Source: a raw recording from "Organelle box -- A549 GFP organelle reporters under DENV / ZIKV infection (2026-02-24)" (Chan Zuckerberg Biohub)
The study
Live A549 human lung adenocarcinoma cells, each well carrying one GFP-tagged organelle marker (MAP4, TOMM70, VPS35, ATG101, RAB11A or PEX3), were imaged in 3D on a spinning-disk confocal, as uninfected controls (two wells) or after adding dengue or Zika virus.

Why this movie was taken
It is one of 9 Zika fields with this marker, all from well D4; dengue (well C4) and uninfected (A4, B4) fields allow comparison. Nobody chose it for what it shows, so it may be uneventful. Left: GFP-tagged ATG101, a marker for autophagosome formation sites, as a maximum projection that may not span the cells' whole depth (gamma 0.7, fixed contrast; the brightest parts can saturate). Right: label-free phase, one plane, reconstructed from brightfield. Only 4 frames, at 0, 6, 12 and 18 h after the first; filming began a few hours after virus was added, dose not given. 0.352 µm per pixel. No channel reports which cells are infected. Cells can move, divide or detach unseen between frames. Bleaching, drift and focus are uncorrected. Fields of one well may overlap and are not independent replicates.

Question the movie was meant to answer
In a well given Zika virus, do the ATG101-GFP signal (level, pattern, position) and the cells' number, shape and phase texture change over 18 h, or stay the same?

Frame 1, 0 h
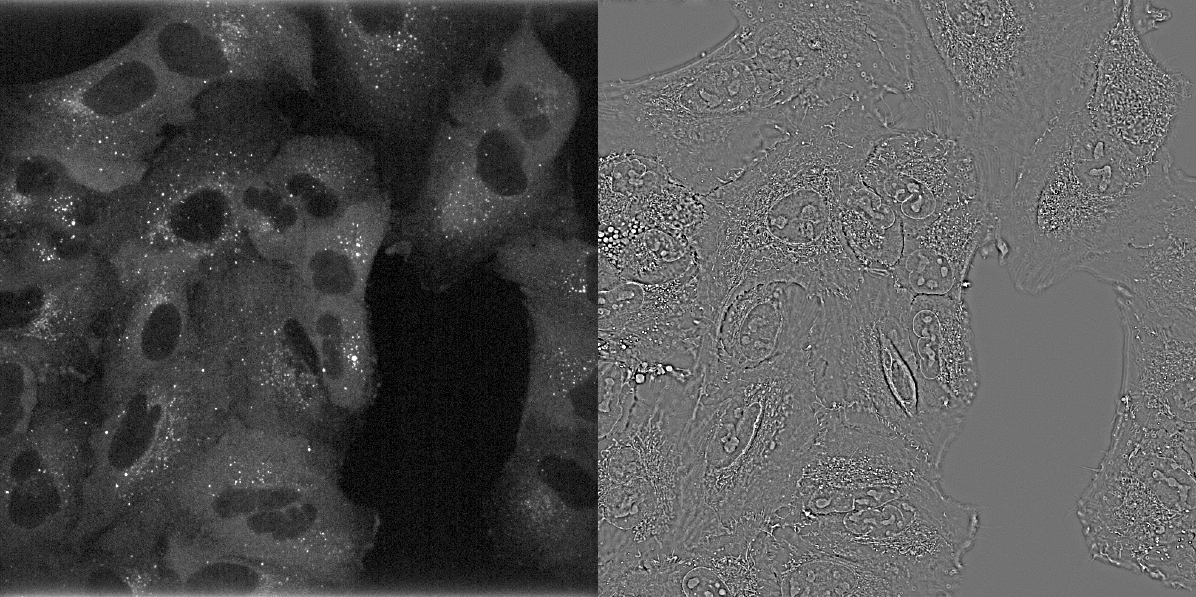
These A549 lung epithelial cells carry GFP on ATG101, a subunit of the ULK1 complex that starts autophagy. ATG101 stabilises its partner ATG13, and the complex is largely cytosolic until starvation or stress recruits it to ER-associated sites, where a phagophore forms. Zika replicates on remodelled ER, and in other cell types it has been reported both to induce autophagy and to turn parts of it against the host, so the movie asks whether this pool shifts as infection could progress.

At this point most ATG101 is diffuse in the cytoplasm and much weaker in nuclei, which stand out as dark ovals. Fine puncta cluster beside many nuclei, consistent with some basal initiation, although a few large, bright spots could be GFP in lysosomes, aggregates or autofluorescence. Diffuse level varies between neighbours, probably reflecting expression and cell thickness.

The cells are flat and spread, with clear nucleoli and granular cytoplasm, and they border a cell-free gap. Several have lobed or multiple nuclei, which could simply be this cancer line's irregular divisions. One cluster at the left margin holds refractile, round vesicles, perhaps lipid droplets or vacuoles. With virus added hours ago and no infection reporter, none of this can yet be attributed to Zika.

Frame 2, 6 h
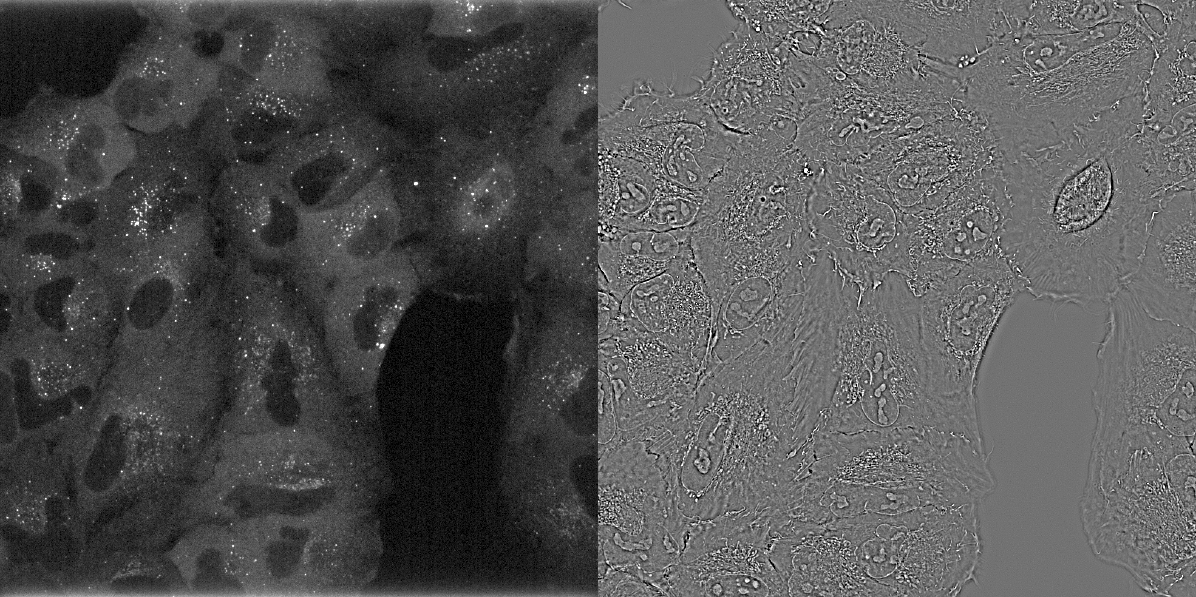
The A549 sheet has mainly rearranged, with no field-wide shift in ATG101. Cells have filled the upper corners of the central gap and advanced from both sides along its length, so it narrows at mid-height from about 52 to 44 µm, with thin, ATG101-poor margins that suggest spreading lamellae. The open strips at the upper right have filled too, while the upper-left one has grown, so movement is not all gap closure. Many cells cannot be matched across six hours, so division and migration are hard to separate.

ATG101 stays largely cytosolic and weaker in nuclei, and its puncta still cluster beside them. Bright puncta per cell area are about the same as at 0 h (18 then, 19 now per 1,000 µm²). A few cells hold denser groups, but others had similar ones at the start, so this is not evidence of rising autophagy initiation.

Above the gap, one compact oval body now stands out, with ATG101 around a small dark centre. The flat cytoplasm around it shows no other nucleus, so this is perhaps one cell's own central region, thickened while its margin stays spread, rather than a fully rounded cell. Early division, contraction under stress or an overlying cell remain possible. The refractile vesicles at the left margin are mostly gone; their cells may have moved or cleared them. None of this specifically indicates Zika infection.

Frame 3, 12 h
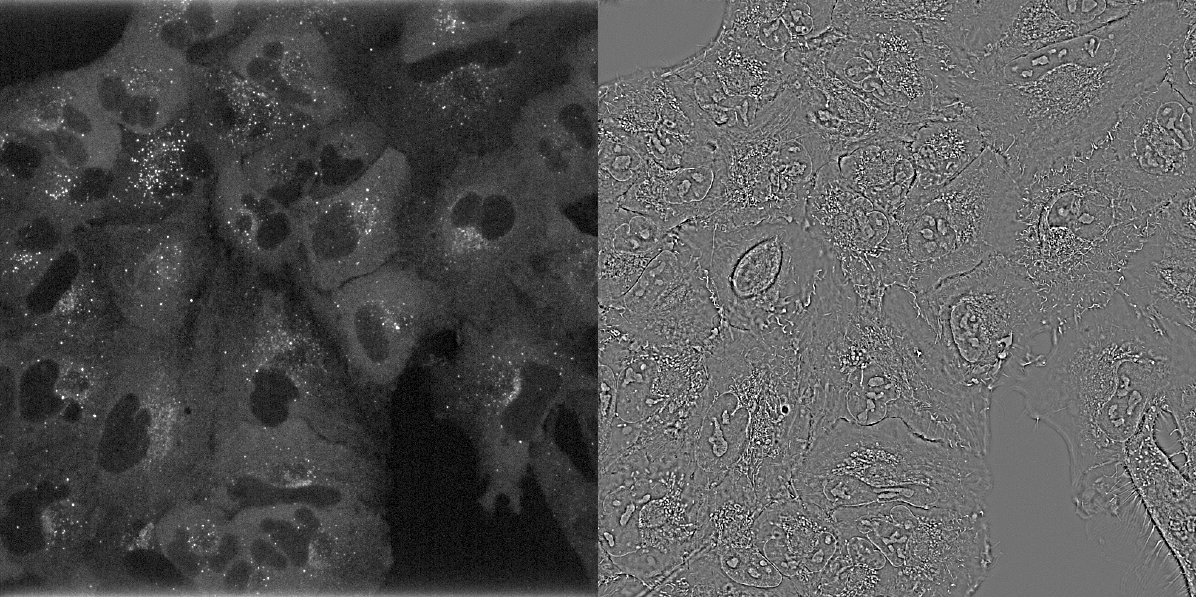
The A549 cells keep remodelling the gap, now in opposite directions. Cells on its right side have pushed into the upper part, while lower down the right edge has pulled back and the gap there has widened slightly; overall it has lost almost half its area since 6 h. A cell at the lower right trails a fringe of fine processes, most likely retraction fibres still anchored to the substrate as its margin withdraws. Such turnover is ordinary for migrating epithelial cells.

Where the first compact oval stood, a flat cell now has two abutting nuclei or one deeply lobed nucleus. If it is the same cell, its thickening was reversible, but six hours hide the link. A second oval has appeared on the left, where a flat cell had a clear oval nucleus at 6 h. It has ATG101 haze, no clear dark nucleus and a still-spread margin with no other nucleus, so it is probably that cell's nuclear region, raised or contracted; mitotic entry is possible but unproven.

ATG101 remains mostly diffuse, and bright puncta are no denser field-wide (about 20 per 1,000 µm²). In the lobed-nucleus cell they crowd into the cleft, where the centrosome and Golgi often sit. In a cell near the top, a smoother zone roughly 10 µm wide now lies beside a long nucleus, with granules and a few ATG101 puncta around it. It could be a Golgi and centrosome region, or the start of an organelle-excluding compartment such as Zika builds from ER, but one cell without a viral label cannot decide.

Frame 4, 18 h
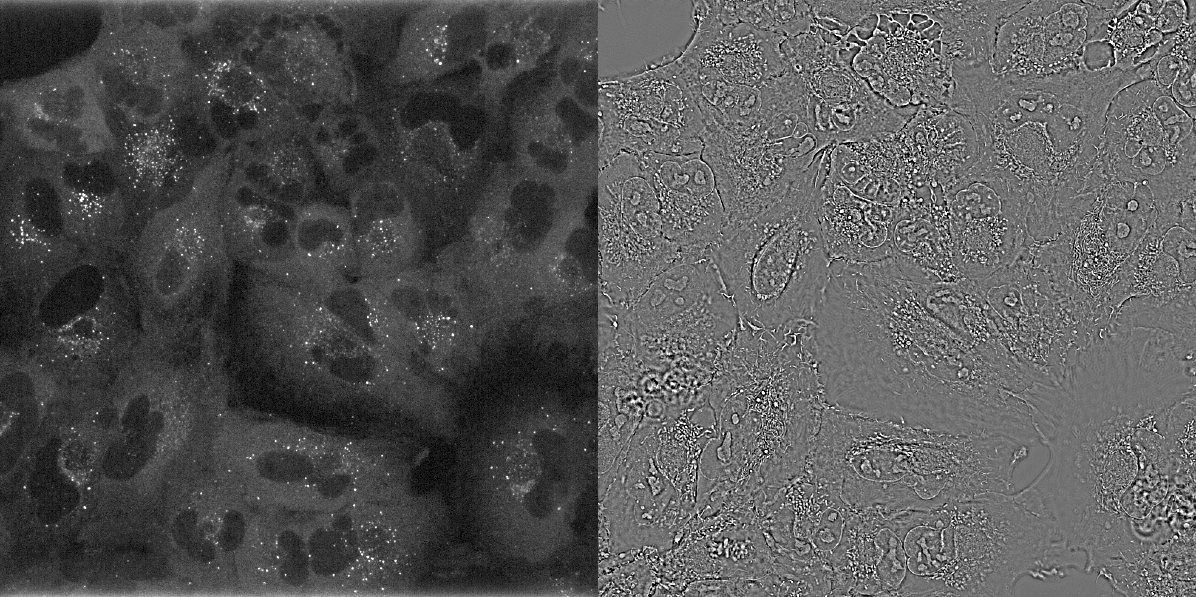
In several A549 cells, ATG101 puncta now ring a rounded zone beside the nucleus. The clearest is near the top, where a U-shaped nucleus wraps around a smooth zone about 15 µm across; coarse granules and puncta are pushed to its rim while diffuse ATG101 remains inside. It is probably the cell that had a smaller zone and a straighter nucleus at 12 h. Zika gathers ER into perinuclear replication compartments of 50-300 µm² [PMC10754076], and in A549 cells viral replication vesicles cluster on one side of the nucleus at the microtubule-organising centre [PMC13288479]. This zone fits that size and place, but an enlarged Golgi or centrosome region is possible, and no viral marker is present.

The puncta have moved rather than multiplied: bright ones stay near 19 per 1,000 µm² of cell, with the same spacing as at 0 h, and diffuse ATG101 is unchanged. Higher autophagy cannot be concluded.

The sheet has closed most of the central gap, leaving a small hole between thin, ATG101-poor lamellae, so the lower-edge retraction did not last.

A cell at the top now has large, rounded, ATG101-free compartments at its margin, and coarse refractile clusters have appeared at the lower left and right. These could be virus-induced vacuolation, stress, or dying material lying on the sheet, since the two clusters look out of focus.

The compact oval on the left persists within a flat cell and shows a nucleus again; if it is the same cell, normal mitosis is unlikely.

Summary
ATG101 stabilises ATG13 within the ULK1 complex [PMC3330011], which waits largely in the cytosol and gathers at ER-associated sites when autophagy starts. In these A549 cells most ATG101 stayed cytosolic and weak in nuclei from 0 to 18 h, and its diffuse level and the density and spacing of bright puncta hardly changed. What changed by 18 h was arrangement: in several cells puncta ringed a rounded zone beside the nucleus, clearest where a U-shaped nucleus enclosed a smooth zone about 15 µm across. A smaller zone, probably in the same cell, was visible at 12 h.

The sheet also spread. Cells narrowed the central gap along its length by 6 h, and at 12 h pushed in above while one edge withdrew below, trailing probable retraction fibres. By 18 h thin, ATG101-poor lamellae had nearly closed it. Compact oval bodies appeared within flat cells at 6 and 12 h; the first was gone by 12 h, while the second persisted at 18 h and showed a nucleus again. Large rounded compartments and coarse refractile clusters were prominent at 18 h. No division was caught.

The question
The movie answers this partly. Level: no clear change in diffuse ATG101. Pattern: bright puncta stay at about 18-20 per 1,000 µm² of cell (0, 6, 12 and 18 h). In three uninfected fields the same count fell, from 21-23 to 13-18, while two other fields of this Zika well rose slightly. This is suggestive, but infection is confounded with well, and fields are few and may overlap. Position: puncta rim juxtanuclear zones in several cells at 18 h.

Cell shape changes as cells spread; cell-covered area rises about 20%, but the uninfected sheets also spread, so this is not a Zika effect. Phase texture changes late: coarse refractile patches grow from about 0.2 to 1.5-2% of the field or cell area by 18 h. They also grew in the two other Zika fields and shrank in all three uninfected fields. That is the best evidence here for a virus-associated change, though no cell can be called infected. Net cell number is unclear, because cells cross the field edges and lobed nuclei make counts unreliable.

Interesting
1. The smooth juxtanuclear zone rimmed by ATG101 puncta resembles the perinuclear compartments that Zika builds from ER [PMC10754076], or the aggresome-like clusters reported in Zika-infected A549 cells [PMC13288479]. Similar rings occur at 18 h in two other Zika fields. Lobed or indented nuclei are also common in uninfected fields, but in the examples examined their clefts held compact puncta clusters or ordinary granular cytoplasm rather than a clear rimmed zone; this was not a blind count. Confidence is high that the zone exists, moderate that it is viral. Stain NS3 or dsRNA, calnexin, pericentrin, GM130 and LAMP1, and count zones blind across all wells.

2. Refractile clusters and large ATG101-excluding compartments at 18 h could be vacuolation, which Zika causes in human myoblasts [PMC7508361], or dying cells lying on the sheet. Confidence is moderate that the clusters are linked to the Zika well, low that they are viral vacuoles. Some uninfected cells also hold round ATG101-free spaces, so those alone are not diagnostic. Stain ER and LAMP1, and add a death dye.

3. The compact ovals at 6, 12 and 18 h lie within flat cells that show no second nucleus, so a contracted or raised nuclear region fits better than one cell engulfed by another. A similar oval occurs in an uninfected field, so it need not be viral. Confidence is low to moderate. Membrane and DNA labels, z-stacks and imaging every 10 minutes would settle it.

